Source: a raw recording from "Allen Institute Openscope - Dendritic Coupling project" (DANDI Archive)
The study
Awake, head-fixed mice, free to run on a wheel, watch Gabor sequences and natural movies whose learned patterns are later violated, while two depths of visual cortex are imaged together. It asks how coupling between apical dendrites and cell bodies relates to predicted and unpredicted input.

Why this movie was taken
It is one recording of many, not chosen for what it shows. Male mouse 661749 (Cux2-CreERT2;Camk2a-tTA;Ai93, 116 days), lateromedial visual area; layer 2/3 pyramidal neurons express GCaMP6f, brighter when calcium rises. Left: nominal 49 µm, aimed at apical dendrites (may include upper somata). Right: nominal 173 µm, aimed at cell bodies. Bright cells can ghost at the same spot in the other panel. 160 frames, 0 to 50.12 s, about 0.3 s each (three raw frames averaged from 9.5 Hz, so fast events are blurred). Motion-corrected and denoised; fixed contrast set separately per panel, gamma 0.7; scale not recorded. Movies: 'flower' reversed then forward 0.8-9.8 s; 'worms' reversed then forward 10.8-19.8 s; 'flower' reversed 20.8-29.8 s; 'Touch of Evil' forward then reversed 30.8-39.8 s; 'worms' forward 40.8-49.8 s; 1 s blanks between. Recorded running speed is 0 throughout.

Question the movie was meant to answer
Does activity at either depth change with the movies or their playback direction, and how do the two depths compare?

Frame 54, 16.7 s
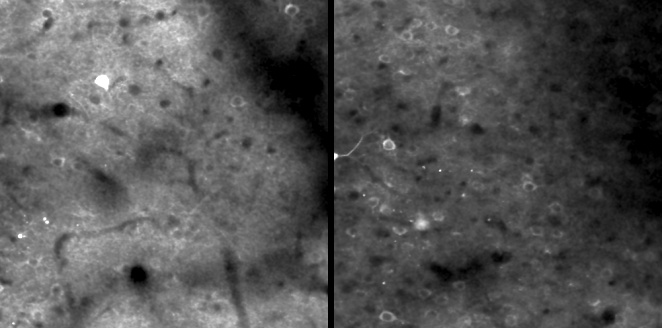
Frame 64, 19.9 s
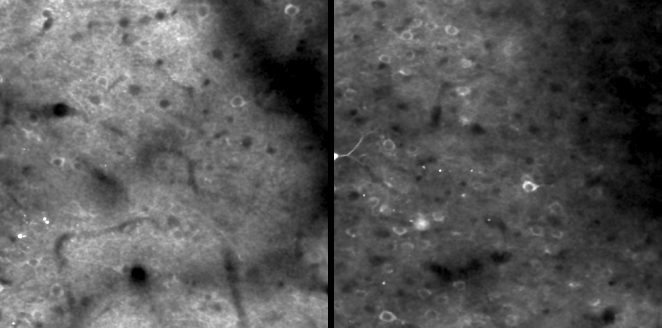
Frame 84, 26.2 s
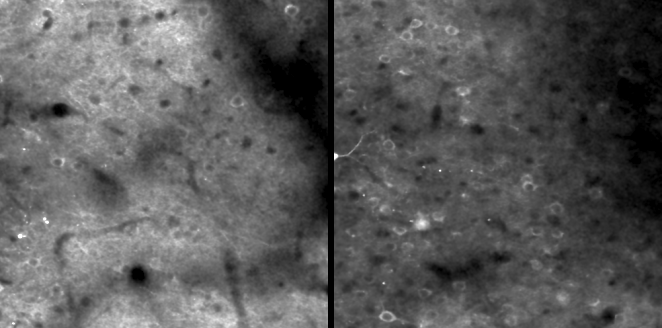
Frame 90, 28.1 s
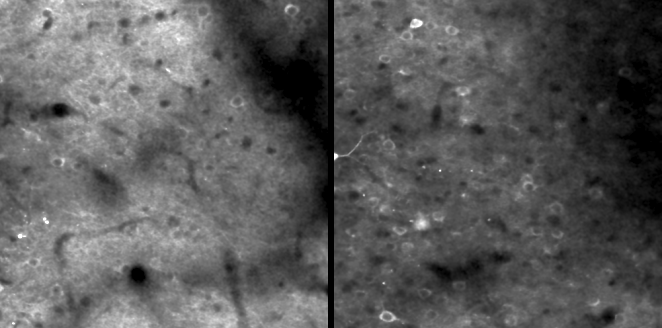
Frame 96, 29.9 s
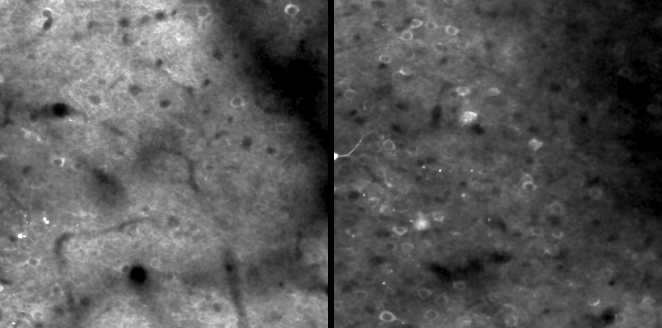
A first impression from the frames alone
Strong bursts only during 'worms'; the latency matches if the first block switched to forward about 3 s in. Seen: this soma is at or near saturation only at 16.7-17.3 s and 43.8-45.1 s, both inside 'worms'. In the forward-only block the rise starts about 2.4 s after onset. In the mixed block it starts near 16.4 s, which would be about 2.6 s after the switch if forward began near 13.8 s instead of the midpoint. That would make the cell forward- and scene-selective. The 'flower' ensemble, if scene-locked in reverse, needs reversed playback to last until about 6-7 s into its block, so both readings hold only if the two blocks switch at different times. This is inference from two bursts.

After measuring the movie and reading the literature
One neuron bursts at one film moment twice
In one mouse, a shallow visual-cortex neuron fired strongly about 2.2-2.7 seconds into the forward 'worms' clip on both of two days tested, but these recordings cannot tell whether it prefers the clip to run forwards.

First, what could not be tested: no fully reversed 'worms' trial and no recorded switch time exist here for this mouse, so forward selectivity remains open.

What is seen is one neuron. In this movie it has two strong bursts, both in 'worms' blocks, and none in three other blocks. It looks like a cell body, its surround stays quiet, frames are not duplicated and burst frames do not shift. Fixed contrast clips its peak. Three-frame averaging and the authors' denoising blur timing by roughly one displayed frame (0.3 s), and the clip was excerpted, but none of these could create a soma that bursts at seconds-long, separated times.

Four days later the same soma, in the same place (patch match far above 138 unrelated patches), bursts in the one forward 'worms' block, with half-rise at 2.18 s against 2.67 s here, and half-fall at 4.95 against 4.85 s. So 2 of 2 forward trials agree, and 3 of 3 strong bursts in the two movie recordings fall in worms blocks. The limits are real: one chosen cell, profile match p 0.09, and of nine ROIs followed from the forward block only this one repeats convincingly. The repeat-day burst also began as the mouse stopped running; another stop that day gave none. The probable same cell burst in a blank screen 31 days earlier, so it is not exclusive to 'worms'.

The mixed-block burst, a single trial, has two good readings. A restart at about 2.5-3.25 s reproduces the forward latency (r 0.87), as the first reader proposed. But reversal alone brings the same scenes at about 4.7-7.1 s, and the burst is at 5.7-7.0 s (r 0.87-0.90). The 'flower' blocks favour long reversal: 3 of 5 independent active spots repeat at the same time in fully reversed and mixed blocks, up to about 6 s; one is mixed and one does not. If both clips switched alike, which is assumed, reversal explains the burst without a forward preference. Against that, strong firing misses the first second of the predicted interval, is about half as long as in forward trials, and the mirror match is not beyond chance (p 0.21). I favour mirror over forward replay only modestly, about 50 to 30%. What drives the cell is untested.

Sparse movie episodes precise across weeks are known in V1 layer 2/3 (PMC8397750); visual-cortical movie-fields largely tolerate scrambled order (PMC10619982). What is left is one superficial LM example.

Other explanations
1. Forward-selective, clip restarted about 3 s into the block (first reader). FOR: template r 0.87 at best switch 2.5-3.0 s. AGAINST: the switch is fitted to this burst; it needs restart and truncation, and a different switch time from 'flower'; mixed width 1.3 s vs 2.2-2.8 s. About 30%. 2. Scene-selective, direction-indifferent, reversed until at least about 6.25 s. FOR: mirror predicts about 4.7-7.1 s, burst 5.7-7.0 s; r 0.87-0.90 for switches 6.25-9 s; one switch time could serve both clips (3 of 5 spots). AGAINST: strong firing misses the first second of the predicted interval; lag-adjusted mirror match not beyond chance (r 0.73, p 0.21). About 50%. 3. Switch near 5 s with the clip clock kept: r 0.83, but uses only the tail of the field and ignores amplitude. Low. A midpoint switch fits poorly for mirror, turnaround and restart (r 0.01-0.32), better for this one (0.65). 4. State, movement or chance. FOR: a blank-screen burst in rec_15985204 as running rose; all three worms bursts fall in bins at 0-2 cm/s, and the repeat-day burst begins near 22.7 s just as running fell from a 22 cm/s bin to 0. AGAINST: the other 0 cm/s bin that day (12.5-15 s) and the still non-worms blocks of this movie have no burst. About 15%. 5. Ghost, drift, focus or averaging: see full report; rejected for the burst itself.

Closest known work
Nearest: PMC8397750 (opened, passages): V1 L2/3 responses to a repeated natural movie are sparse episodes, precise in time across weeks, variable in gain. Same: one episode at the same clip time on two days. Differs: V1, 30 s clip, 30 trials a session; no reversed playback in passages read. Left as new: only one example cell in LM, very superficial. PMC8397766 (opened, passages): movie response peaks gained and lost over weeks in V1. PMC10619982 (opened, passages): movie-fields; visual-cortical selectivity survives scrambled order, so order-indifferent scene responses are plausible. PMC10860604 (opened, passages): same programme, pattern violation, no natural movies in passages read.

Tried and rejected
Cross-day denominator: 9 ROIs active in forward worms here could be followed (one more lay at the edge). Only this cell repeats convincingly; its deep-panel ghost is one of the 9. One more had r 0.81, p 0.01, but a poor spatial match (0.36) and a peak at the clip's end. The other six do not repeat clearly. So cross-day stability is not a population claim. Block-by-block population correlation for switch times: no power; in mouse 690226 even two fully reversed worms blocks did not match on the diagonal. Deep ROI 26 looked mirror-matched but is also active around blanks in the stills, so not used. Six-model mapping grid: several fit at r 0.83-0.90, so undecided. Running as sufficient driver: rejected (r -0.42 with binned speed on the repeat day).

